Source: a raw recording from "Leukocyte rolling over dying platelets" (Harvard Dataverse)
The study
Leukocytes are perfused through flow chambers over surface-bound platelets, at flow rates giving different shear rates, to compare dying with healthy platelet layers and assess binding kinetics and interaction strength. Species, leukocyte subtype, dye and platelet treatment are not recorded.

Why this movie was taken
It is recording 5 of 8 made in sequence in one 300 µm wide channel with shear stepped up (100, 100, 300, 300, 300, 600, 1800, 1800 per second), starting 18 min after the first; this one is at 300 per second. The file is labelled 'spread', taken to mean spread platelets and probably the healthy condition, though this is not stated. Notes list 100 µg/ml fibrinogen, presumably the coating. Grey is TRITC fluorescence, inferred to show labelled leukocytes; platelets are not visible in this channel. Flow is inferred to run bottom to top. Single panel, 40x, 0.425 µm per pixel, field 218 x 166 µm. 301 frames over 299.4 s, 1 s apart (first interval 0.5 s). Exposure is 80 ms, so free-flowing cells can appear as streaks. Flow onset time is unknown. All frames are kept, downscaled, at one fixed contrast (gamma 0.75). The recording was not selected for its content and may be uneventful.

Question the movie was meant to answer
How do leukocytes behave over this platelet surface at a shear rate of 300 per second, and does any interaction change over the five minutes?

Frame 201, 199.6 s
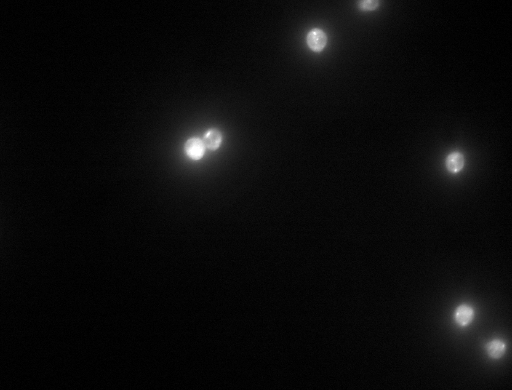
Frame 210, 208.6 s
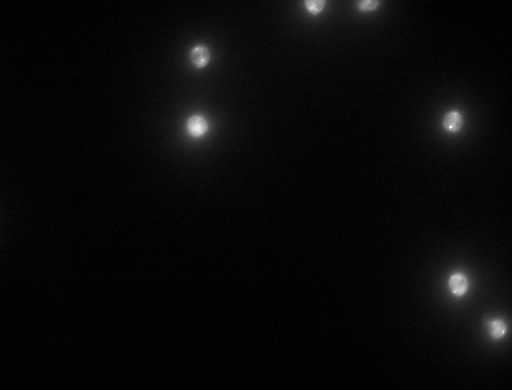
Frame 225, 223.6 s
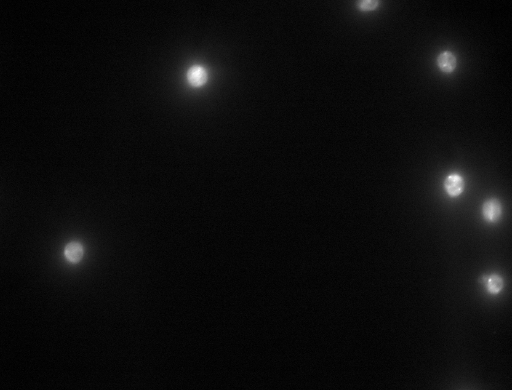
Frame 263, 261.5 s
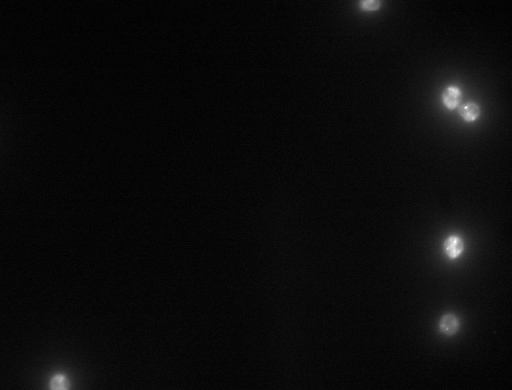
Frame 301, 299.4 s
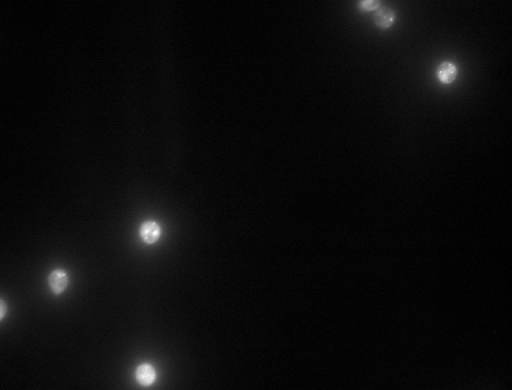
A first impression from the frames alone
A surface-fixed punctum trails a nearly stopped leukocyte, then vanishes from its rear as the cell runs on. Seen: from 277.4 to 282.4 s a small bright punctum stays fixed on the surface while the cell body edges up to about 3 µm ahead. At 281.4 s it lies clearly outside the body. At 283.4 s it is gone from the rear and the cell runs at about 5 µm/s. Inference: a labelled structure, such as a membrane tether tip, a clustered adhesion patch or an attached vesicle, was carrying the load. Its fate matters. A tether broken near the cell should leave the punctum on the platelets, whereas release at the platelet end should let it retract with the cell. Since it vanished from the rear and a punctate dim cell is seen near the downstream edge at 290.4 s, release at the platelet end is possible but unproven. Established: neutrophils pull long membrane tethers that bear load during rolling. Label concentrated in a discrete anchored spot is less expected than a thin tether.

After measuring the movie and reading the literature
Bright spot briefly anchors a stalled rolling leukocyte
Once in this recording, a bright spot under a rolling white blood cell stayed almost fixed on the platelet surface for about seven seconds while the cell moved past it and stalled, then was gone from that place within one second as the cell ran on.

First, what could not be decided. Whether the bright spot held the cell back, what it is made of, and whether it later came round on the same cell are all untested or inconclusive here. The test meant to follow the cell's rotation after release failed: four of six steps fit no better than unrelated frames.

What is seen, in one cell of 33 tracks, is clear. A bright spot appears under a dim rolling leukocyte in frame 277 and moves only about 1 um in 7 s while the cell moves about 7 um over and past it. It ends 1.3-1.7 um outside the rear edge, and the cell almost stops. One frame later the site is empty, a faint tail shows behind the cell, and the cell runs at about 5 um/s. The site was empty before the cell came, so it is not an old mark, and nothing stays behind on the platelets.

The best reading, about 70%, is a labelled structure on the cell that attached to the surface, was drawn slightly out as a short tether, and let go at or near the surface. Signal joins it to the body, but over 2-3 px that could be blur. A break near the cell, with the tip washed off within a second, remains possible.

Several results limit the story. Spots that stay fixed while a cell turns over them are ordinary. Slow runs of 6-12 s occur in 4 of 33 tracks, and an earlier bright contact of this cell did not stop it. I had thought a knob at the leading edge before and after was the same structure coming round. By one criterion, however, edge spots occur in 214 of 1098 frames of other cells, and for rolling without slip the travel from frame 284 to 290 would bring a rear spot back to the rear. That the frame-276 knob was the one planted is about even; that it returned in frame 290 is about 25%.

No other movie of three shows the full event. The matched recording has none in 379 cell-frames.

No projection or averaging was used. Downscaling, gamma and 8-bit coding could soften the neck but not fix a spot in place while its cell moves; no frames repeat. Sampling at 1 frame/s hides the release itself, and the 80 ms exposure blurs fast motion.

The nearest work opened, PMC4928115, shows anchored tethers behind neutrophils and forward jumps when they break. A bright anchor is therefore expected, contrary to the first reader. This is one more likely example, over platelets. Two-colour imaging at 50-100 frames/s would settle identity and release.

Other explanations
(a) Debris or old surface mark: about 3%; site empty before and after.
(b) Tether broke near the cell and the tip was then lost into the flow within 1 s: about 15%. It did not remain on the platelets; at 1 frame/s wash-off and retraction are not separable, though the frame-285 tail favours retraction.
(c) Ordinary rolling of a surface spot or granule: about 15%. Explains fixity under the body (23 chains in main, 5 in movie 4); explains less well 1.3-1.7 um outside the rear.
(d) The leading-edge knobs are other spots. Favoured for frame 290 (about 75%). Against the one-knob cycle: by one uniform criterion, 214 of 1098 other-cell frames in this movie and 67 of 379 in movie 4 also have an edge spot, with 119 and 36 front-edge spots (some may be neighbour glow), so such a knob is not distinctive. Without slip, the 60.5 px from frame 284 to 290 is about 330 degrees, which returns a rear spot to the rear; 96.5 px (269 to 276) is about 1.5 turns. A separate front spot present in frames 279-284 (428,79-84) would return to the front after one turn. Sightings at 265 and 266 do not fit a 96 px period. The rotation fit meant to decide this gave about 188 degrees for 284-290, which would suit rear to front, but four of its six steps are within the null range, so it is inconclusive.
(e) Attached platelet, fragment or vesicle rather than leukocyte membrane: open, about 35%; one channel, unknown dye.

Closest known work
Nearest: PMC4928115 (opened), fluorescent mouse neutrophils on P-selectin. Same: anchor points behind the cell (bright dots in the qDF work it cites), tethers from 1.2 um long, forward microjump when a tether breaks, detachment from the substrate. Differs: P-selectin instead of platelets, 6-10 dyn/cm2, many tethers per cell. Left as new: only this one instance, over platelets at 300 per second, with a conspicuous spot under the cell before it trails.
PMC5349612 (opened): HL-60 rotation tracked by cell spots; adhesion patches recur each turn. Differs: no visible protruding anchor.
PMC8230032 (opened): review; covers retraction, slings, fragments left behind, and lists Schmidtke and Diamond 2000 on neutrophil tethers on platelets (not opened; not found).
PMC3656870 (abstract only): tethers as units of monocyte arrest.

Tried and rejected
Withdrawn from the first draft: that one knob returns once per revolution. The control found edge spots common on other cells, and rotation fits could not decide. Also withdrawn: a resolved neck, and the 1800/s cell as a repeat.
First automated search gave no output, rewritten in a check. Loose knob counts were mostly neighbouring cells, hence the strict filter, which still keeps spots near 0.95 of the body radius. Gaussian fits failed or were unusable in frames 281-283; profiles and local maxima were used. A chain at frames 69-73 came from two touching cells. A 600/s candidate (frames 44-66) showed no clear outside knob. A rear spot in main frames 3-8 moves with its cell, so rear spots need not be planted.
Not runnable: dual colour, higher frame rate, raw full-resolution images.

